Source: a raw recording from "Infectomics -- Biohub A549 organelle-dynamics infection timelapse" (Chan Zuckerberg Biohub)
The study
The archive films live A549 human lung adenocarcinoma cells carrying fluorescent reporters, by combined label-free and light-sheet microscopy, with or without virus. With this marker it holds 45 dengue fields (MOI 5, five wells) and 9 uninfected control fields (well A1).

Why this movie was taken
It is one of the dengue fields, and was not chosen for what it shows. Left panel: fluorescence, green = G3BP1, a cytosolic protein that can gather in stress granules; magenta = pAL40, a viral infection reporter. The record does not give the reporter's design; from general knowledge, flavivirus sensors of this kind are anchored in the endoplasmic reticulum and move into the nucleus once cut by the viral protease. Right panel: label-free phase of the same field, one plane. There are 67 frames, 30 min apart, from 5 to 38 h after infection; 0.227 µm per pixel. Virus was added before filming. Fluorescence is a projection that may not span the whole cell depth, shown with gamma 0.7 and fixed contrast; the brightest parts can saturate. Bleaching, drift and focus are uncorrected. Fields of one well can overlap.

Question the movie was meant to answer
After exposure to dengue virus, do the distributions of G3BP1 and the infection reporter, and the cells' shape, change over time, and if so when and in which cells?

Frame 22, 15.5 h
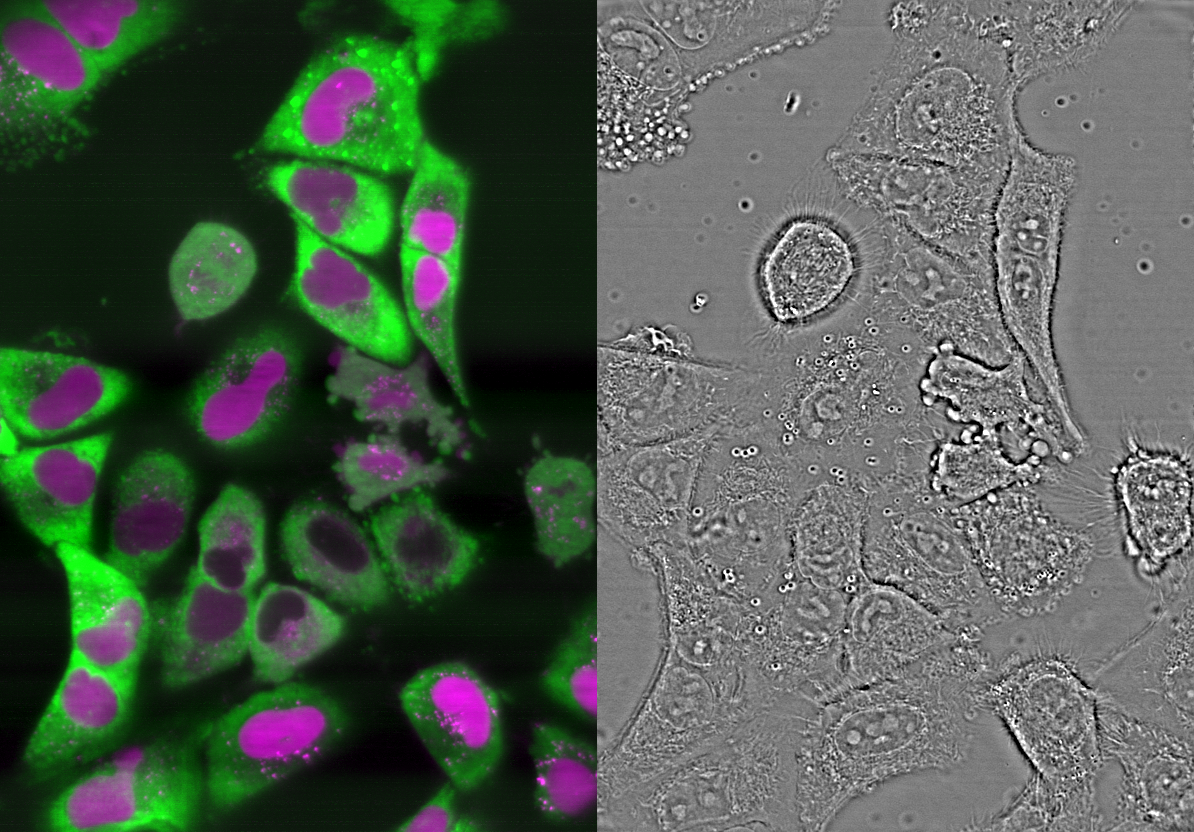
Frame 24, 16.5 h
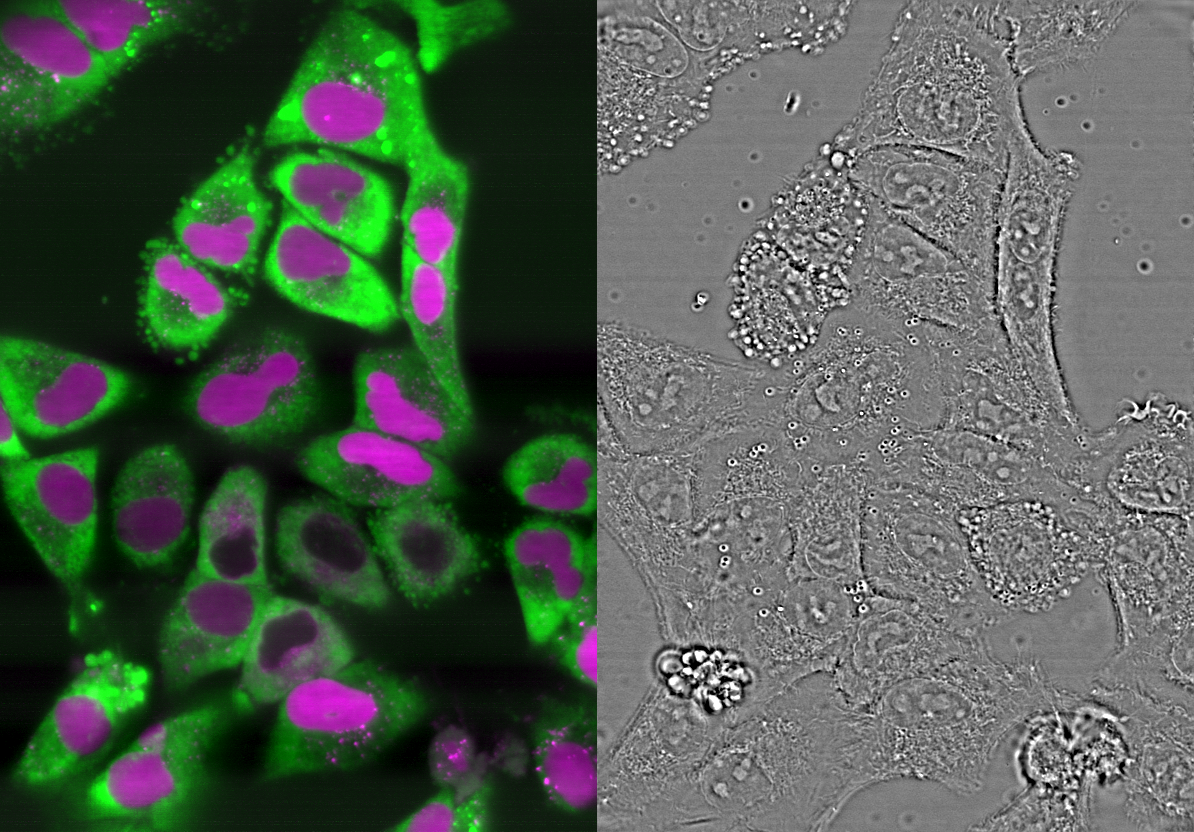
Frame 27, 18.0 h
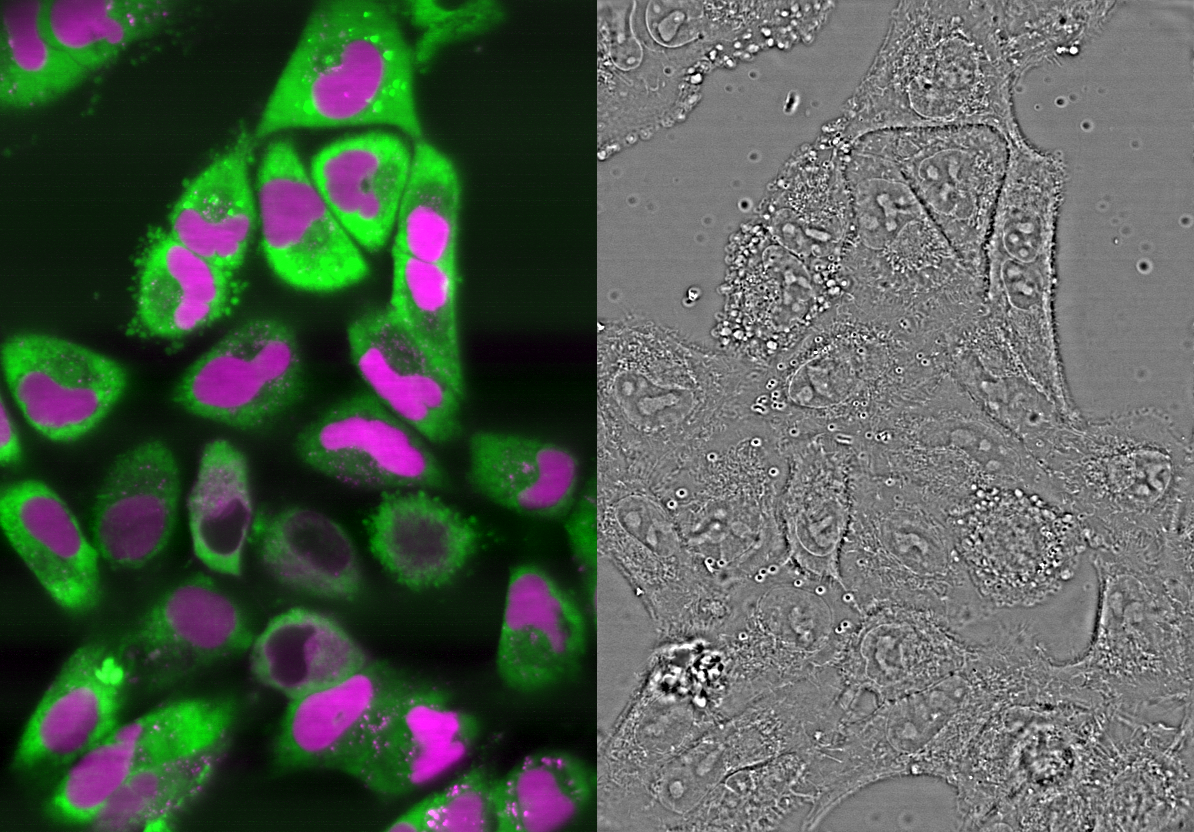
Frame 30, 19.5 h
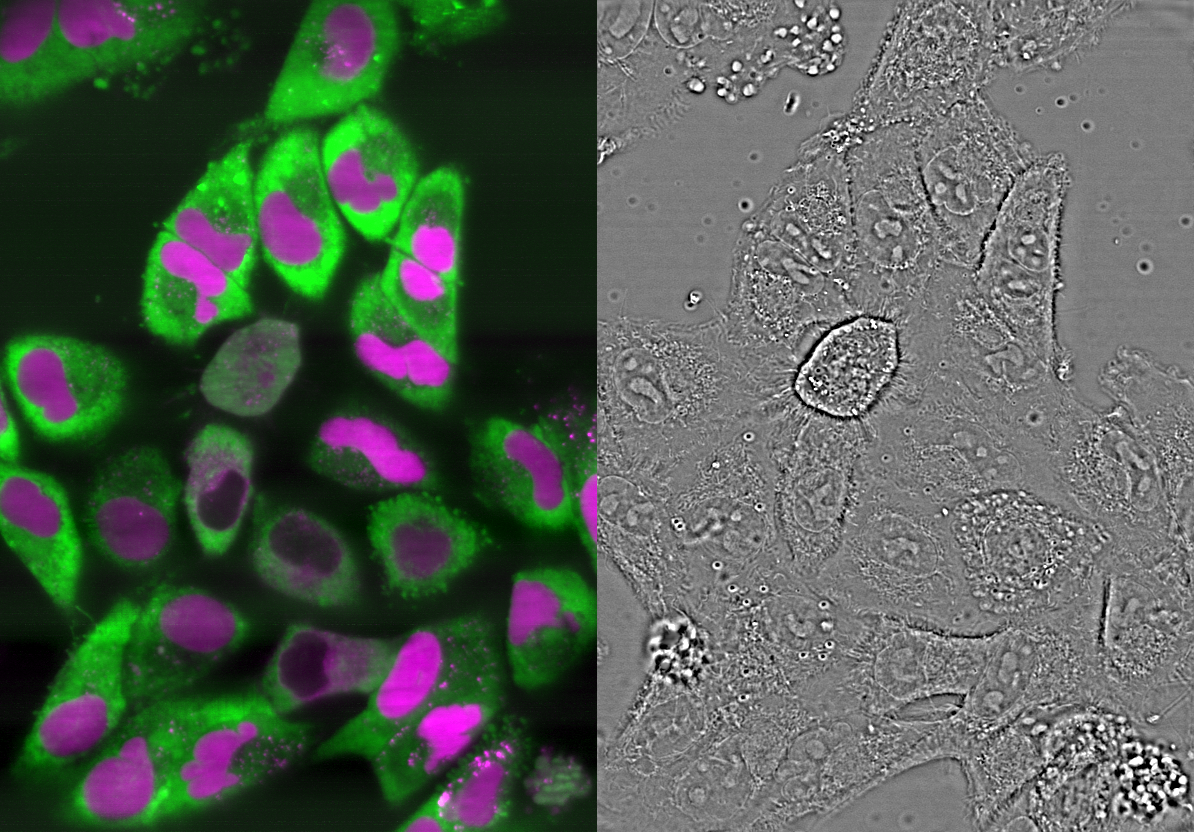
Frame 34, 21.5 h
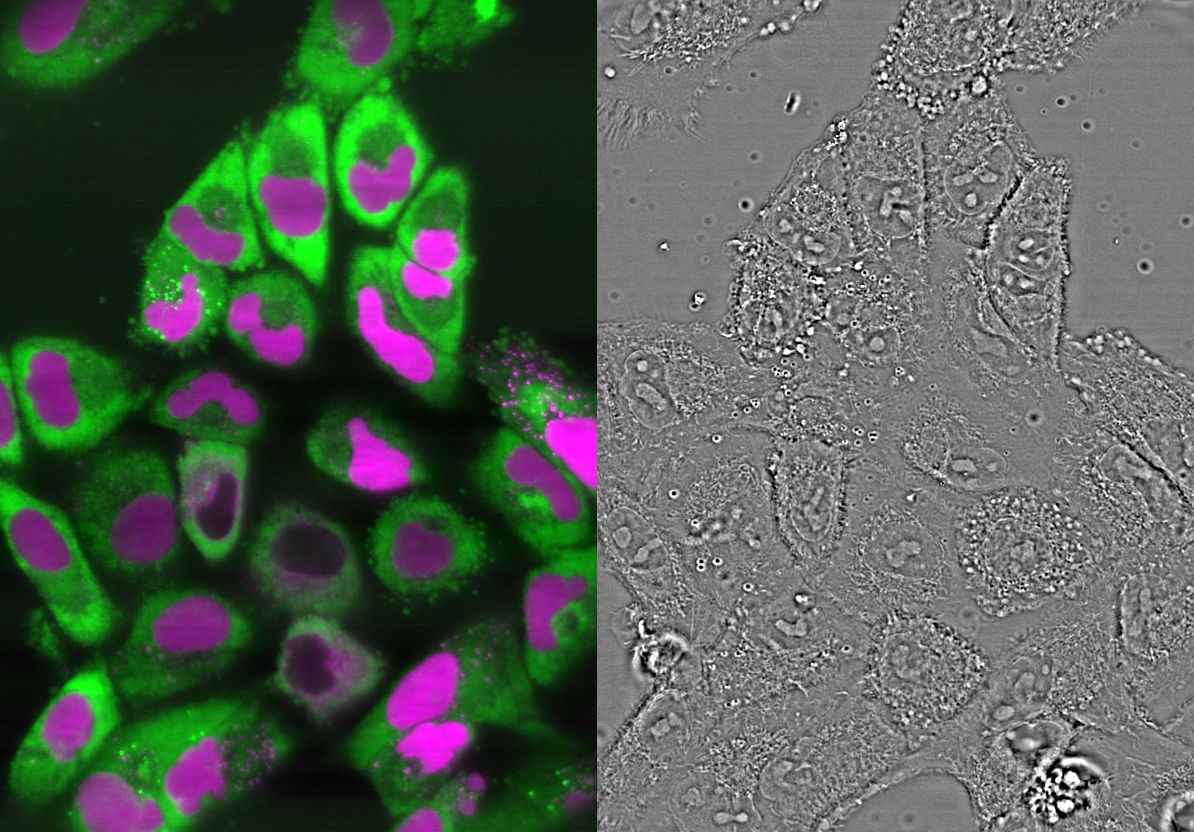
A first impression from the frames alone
Cells that lose their G3BP1 spots die soon after, while two cells that keep them survive. Seen: the uppermost cell forms spots at 15.5 h, largely loses them by 19.5 h and dies by 22 h. The upper packed cell loses large bodies at 26-26.5 h and is a bleb cluster by 28 h. The large upper-left cell has fine dots at 36-36.5 h, smooth G3BP1 at 37-37.5 h and is dead at 38 h. The trio's middle cell and the lower-left cell keep spots for many hours and are alive at 38 h. Known: stress granules can be protective. Inference: dissolution may mark failure of the stress response rather than recovery, so it could predict death. Exceptions weaken this: the heart-nucleus cell's spots dwindled and returned without death, and the lower packed cell died after its spots had thinned and then returned.

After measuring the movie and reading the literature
Losing G3BP1 spots need not mean death
In dengue-exposed lung cells, protein spots vanished shortly before death in 5 of 19 hand-scored cases but were followed by longer survival, division or new spots in 13, so spot loss alone did not reliably foretell death, though a short-term rise in risk is not excluded.

Tests that could not be run come first: no blinded scoring, no death rate for cells that never formed spots, no second granule marker, no perturbation. Cause is therefore untested.

The first reader proposed that dengue-exposed A549 cells that lose their G3BP1 spots die soon after, while cells that keep them survive. The three deaths it describes are real. The uppermost cell's spots appear at 15.5 h, fade to almost none by about 20 h, and it is a bleb cluster at 22 h. The upper packed cell loses large bodies by 26 h and is a bleb cluster at 28 h. The large upper-left cell has fine dots, is smooth for two frames and is dead at 38 h.

The contrast with survivors fails in one of its two cases. The trio's middle cell has no spots for about 3 h, forms them again and is alive at the end. Two unlisted cells lose spots and live on for 6 and 12 h; the second then rounds up to divide. The lower packed cell dies with granules visible.

Across the main field and wells A3, B2 and B3, 19 losses were scored by eye. Five were followed by death within 3 h and one at about 5 h. Thirteen were not, though one of those cells later shrank and its track was poor. Four cells, including one in A2, died with spots present or only thinned. In the frames viewed, one control field shows no spot-bearing cells.

Part of this speaks against my reading. The death rate in the 3 h after loss is nominally higher than with spots (5 in 48.5 cell-hours against 4 in 135.5; p=0.06), weakening to p=0.15 without the longest-lived cell. If two thinned cells are scored as losses, the excess becomes clear (about 7 in 52 against 2 in 132, hand arithmetic). Some living spotted cells were left out, which would widen it further.

The reading I keep is narrow: in these scored cells loss is not a reliable sign of death, and spots are transient and sometimes recur. That they are stress granules is inferred. A dispersal step belonging to dying remains possible in a subset; that lost protection causes death is not supported.

The nearest paper opened mentions sporadically oscillating granules in dengue-infected Huh7 cells (PMC5225315). Flaviviruses are reported to promote granule disassembly (PMC8857493), and in chemical stress persistence goes with death (PMC9562925). The record reports no result. The few searches found no test of granule loss against single-cell fate in dengue. The limited projection depth and 30 min sampling could have produced single losses, but hardly all.

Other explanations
1. Dispersal is an early step of dying, 0.5-2.5 h before blebbing, in a subset. For: 5 of 19 losses, perhaps 7 of 21 if thinning counts; in the uppermost cell the nuclear reporter display level also falls (171 at f23, 124 at f28, 93 at f33), so the cell was changing as a whole. Against: granules present into death in the main lower packed cell and to the last frame before death in an A2 cell; small granules in two corpses after apparent loss (main upper packed, A3 vacuolated). About 0.28. Can coexist with the best explanation.
2. Loss of protective granules causes death (first reader). For: order of events only. Against: 13 of 19 losses without prompt death; deaths with granules. Cause untested. About 0.04.
3. Spots are blebs, or loss is an optical effect. For: blebs surround the packed cells; the projection may not span the cell depth. Against: many spots are sharp and perinuclear in flat cells whose neighbours stay in focus. About 0.03 overall; may affect single calls.
4. Selection and late-movie deaths could produce the apparent excess under any reading; the missing spot-free baseline leaves this open.

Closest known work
Nearest opened: PMC5225315 (passages; Roth 2017) states that the authors' earlier work found few, sporadically oscillating stress granules in dengue-infected Huh7 cells, and detects none in fixed DENV-infected Huh7. Same: sporadic reversible granules with dengue. Differs: cell line, eIF3B marker, no per-cell fate in the passages read. What is left as new here: only a small hand-scored set setting granule loss against the fate of single A549 cells.
Ruggieri 2012 (PMC3873964; tried, not openly available; title from the reference list): oscillating translation and stress granules in virus infection; a lead only.
PMC9562925 (passages): in prolonged chemical stress, cancer cells that clear granules survive and persistent granules go with apoptosis; opposite to the first reader's idea, no virus.
PMC8857493 (passages): flavivirus NS4B with VCP-NPL4 promotes granule disassembly, so loss need not mean a failing stress response; mainly JEV; no death timing in the passages read.
PMC3832613 (abstract only): granule disassembly and G3BP1 cleavage in coxsackievirus infection.
PMC9450892 (abstract only): slower granule clearance with chemotherapy linked to cell death; no virus.

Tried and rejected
Whole-field automatic spot counts: even with strict thresholds the control gives 26-60 objects per frame (cytoplasm texture), so no per-cell claim rests on them. Per-cell counts along tracked cells respond to neighbours, nuclear edges and blebs; images decided. B2 cell L2 was lost by the tracker and excluded. Two A2 cells were viewed but not scored: a brief episode at f23, and a cell whose spots at f37-38 gave way to a perinuclear body and which was alive many hours later. A check printed nothing. Reporter level was checked in only four cells and not tested against fate.
Artefacts: no averaging over cells was used. No frozen frames; a jump at f39-41 is read as a field shift; green saturation at most 1.5%. The projection may miss spots out of its depth, most of all when a cell rounds up for division or death; gamma display compresses spot contrast; 30 min sampling can miss brief episodes and blur the order of loss and death. These could have produced single losses, but hardly all of the flat-cell cases.

